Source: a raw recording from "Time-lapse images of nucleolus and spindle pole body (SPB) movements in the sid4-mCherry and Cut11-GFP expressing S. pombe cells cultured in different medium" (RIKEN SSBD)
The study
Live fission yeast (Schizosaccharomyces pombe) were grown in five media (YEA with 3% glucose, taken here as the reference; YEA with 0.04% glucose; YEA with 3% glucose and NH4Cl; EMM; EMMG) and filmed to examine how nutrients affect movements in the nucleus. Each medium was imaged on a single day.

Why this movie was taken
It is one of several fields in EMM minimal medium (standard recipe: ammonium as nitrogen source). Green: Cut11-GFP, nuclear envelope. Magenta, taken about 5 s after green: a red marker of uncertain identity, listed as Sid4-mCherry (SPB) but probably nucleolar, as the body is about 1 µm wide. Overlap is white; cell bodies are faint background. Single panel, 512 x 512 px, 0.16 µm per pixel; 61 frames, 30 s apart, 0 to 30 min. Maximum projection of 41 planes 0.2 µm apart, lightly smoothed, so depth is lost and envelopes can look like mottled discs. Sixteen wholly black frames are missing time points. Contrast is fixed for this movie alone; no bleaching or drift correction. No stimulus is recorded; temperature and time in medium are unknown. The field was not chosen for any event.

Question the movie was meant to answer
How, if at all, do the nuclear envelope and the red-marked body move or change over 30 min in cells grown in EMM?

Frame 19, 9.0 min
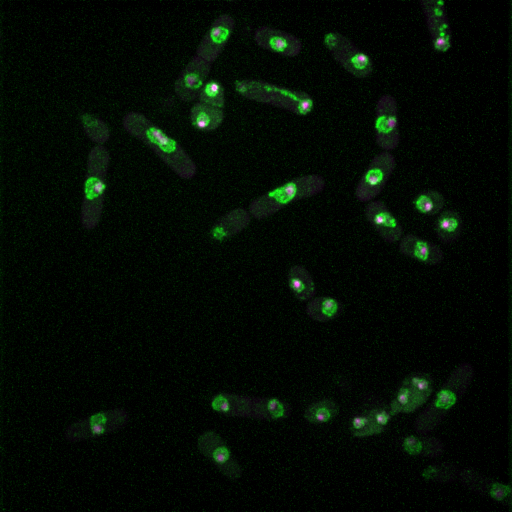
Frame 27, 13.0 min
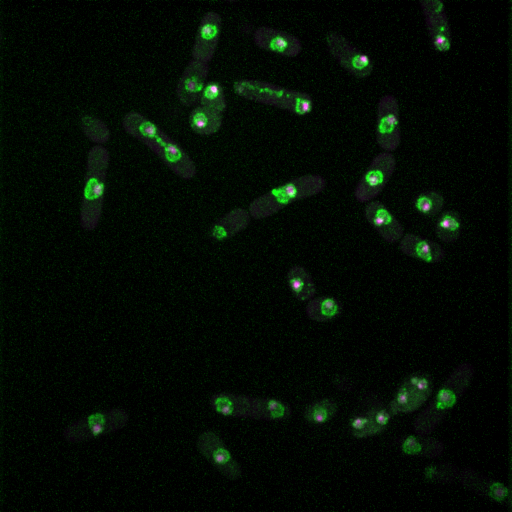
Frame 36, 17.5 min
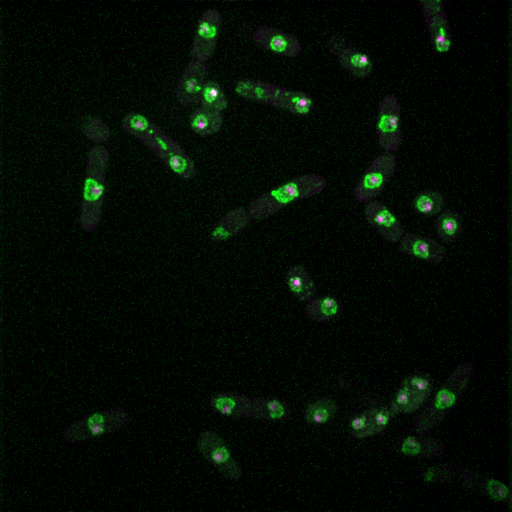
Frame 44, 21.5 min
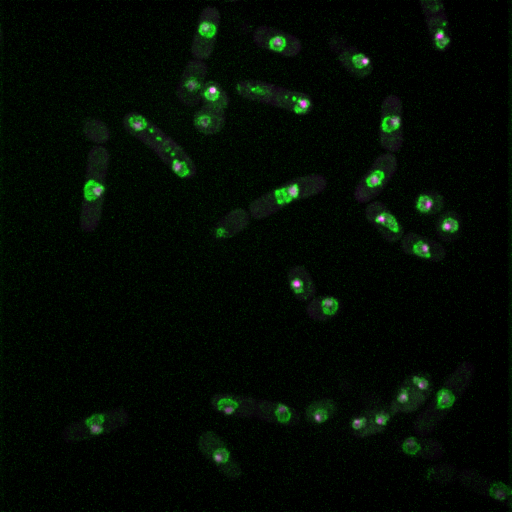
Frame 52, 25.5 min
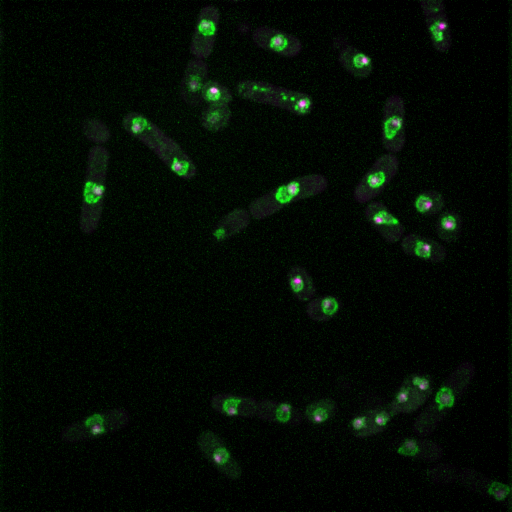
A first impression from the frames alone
Cut11 gaps open beside both daughters first, leaving a central rod. Seen: the bridge stays largely joined to about 16 min. By 17.5-18.5 min a central Cut11 rod remains, with gaps on both flanks, and it breaks into a row of beads by 21.5 min. Established: in fission yeast the anaphase bridge has pore-poor flanks, where Les1 acts, and a pore-containing midregion whose disassembly allows local envelope breakdown. Inference: the flank gaps may be pore-excluding but intact membrane, so the first Cut11 gaps need not mark severing or sealing. The notes treat the gaps as probable local disassembly, and this alternative would change that timing.

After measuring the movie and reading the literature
Pore-marker gaps precede loss of the nuclear bridge
In one dividing fission yeast cell a nuclear-pore marker vanished on both sides of the bridge between the daughter nuclei while the nuclei kept moving apart for about five minutes, so those early gaps may be pore-free membrane and not the actual cut, but no membrane marker was imaged to prove it.

First, what could not be tested: no membrane, Les1, spindle or import marker was imaged, so whether membrane remains in the gaps is inferred. The pattern is complete in one cell.

When fission yeast divides its nucleus, the daughters stay joined by a thin envelope tube round the spindle. In this EMM cell the pore-associated protein Cut11 disappears from both sides of the tube before its middle. At 13.0 min the bridge is continuous (123 or more in every third). The left flank falls to 45 at 15.0 min; the right flickers and drops to 33 at 16.5 min; by 18 min both read about 20 and the rod over 100. Cytoplasm reads 16 +/- 7. Signal averaged across the bridge agrees up to 17.5 min. Bleaching is about 7%. Projection should not create such gaps, though raw stacks were not available.

The reader's timing needs correcting: the left gap opens near 15 min, the sides differ by about 1.5 min, and a bead beyond each gap outlasts the rod.

Do the gaps mark severing? Probably not in this cell. The daughters separate at 0.68 +/- 0.02 um/min from 15 to 19 min with the left gap open, stop near 20 min, and the rod is lost by 21.5 min. Published work reports a continuous membrane bridge where pore protein is discontinuous and centre-enriched, then centre-outward membrane loss, spindle disassembly and approach of the daughters (PMC11148042). Les1 stalks could account for pore-poor flanks (PMC9018073).

The evidence against deserves equal weight. The approach of the daughters in this cell is only 0.6-0.8 um by three measures and absent by another. Across cells it accompanies bridge loss in 3 of 5 (A, B, slightly C) and not in D or clearly E, so it is a weak clock. The rod itself dips to 53-58, as loosely spaced clusters would. And the order is not general: of six divisions scored in the YEA movie, four broke first in or near the middle and two showed weak one-sided loss first. No second EMM division could be followed to its end, so nothing can be said about medium.

What remains is one case consistent with known pore sorting, with a caution that a Cut11 gap alone should not be scored as severing. The record does not report it. The two primary papers could not be opened and may already show it. Loss of a membrane marker at the flanks at 15-16.5 min would refute this reading.

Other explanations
(a) Real membrane break at the flanks, with a spindle that goes on elongating: about 0.18. For: Cut11 reaches cytoplasmic level; retraction is weak as a clock (3 of 5 cells). Against: elongation continues 4-5 min; published membrane loss begins at the centre. Not excluded without a membrane marker.
(b) Sparse Cut11 clusters thinned by bridge stretching, without specific flank sorting (membrane also intact): about 0.14. For: bridges are beaded and variable, the right gap flickers, the rod has internal dips to 53-58, and the pattern is seen in 1 cell. Against: rod persists 4-5 min between two stable gaps.
(c) Imaging artefact: about 0.03. Maximum projection cannot readily make a gap over a bridge within the 8 um stack, but smoothing and display limits could hide a dim bridge, and raw stacks were not available. Bleaching is only about 7%, no black frame falls at 14.5-16.5 min, and beads beyond the gaps stay visible.

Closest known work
Nearest opened: PMC11148042 (Nageshan 2024; passages opened). Same: pores discontinuous and centre-enriched on a continuous membrane bridge; centre-outward loss; daughters then approach. Differs: Nup60 and Bqt4, not Cut11; no flank gap lasting minutes reported in the passages read. What is left as new: only the timing in one cell, a Cut11 flank gap about 5 min before rod loss, and the daughter-side beads that outlast the rod.
PMC9018073 (2022; passages opened). Same: Les1 stalks confine breakdown to the centre; cites Exposito-Serrano 2020 for Ase1-dependent pore sorting; captions describe Cut11-mCherry kymographs of anaphase bridges (Fig. 3C, Fig. 4 supplement 1), which may show similar gaps. Differs: measures microtubule growth.
PMC8129912 (Dey and Baum review; passages opened). Same: a subset of pores at bridge centre is removed, fenestrating the membrane; stalk tips are sealed. Differs: no Cut11 time course.
PMC4813296 (passages opened): Cut11-GFP mitosis, no bridge-gap account in passages read.
Dey 2020 (Nature) and Exposito-Serrano 2020 (Curr Biol) were not found in the open search and not read; they are the likeliest to show this already.

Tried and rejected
Bleaching and missing frames as the cause: rejected. Straight-line profiles mis-seeded a daughter in cell D; repeated on least-cost paths. Disc-filter tracking failed on B, D, E and G and is not used for them; a check replaced it, with unreliable frames where daughter sizes jump. The earlier claim that cell E supports the retraction clock (10.3 to 9.2 um) is withdrawn: separation returns to 10.2 um at f45 and a check shows no clear fall. Medium effect: not testable, one scorable EMM cell against one YEA movie. Red channel as SPB or leakage reporter: not attempted, identity uncertain. Montage crops that missed their cell were redone.

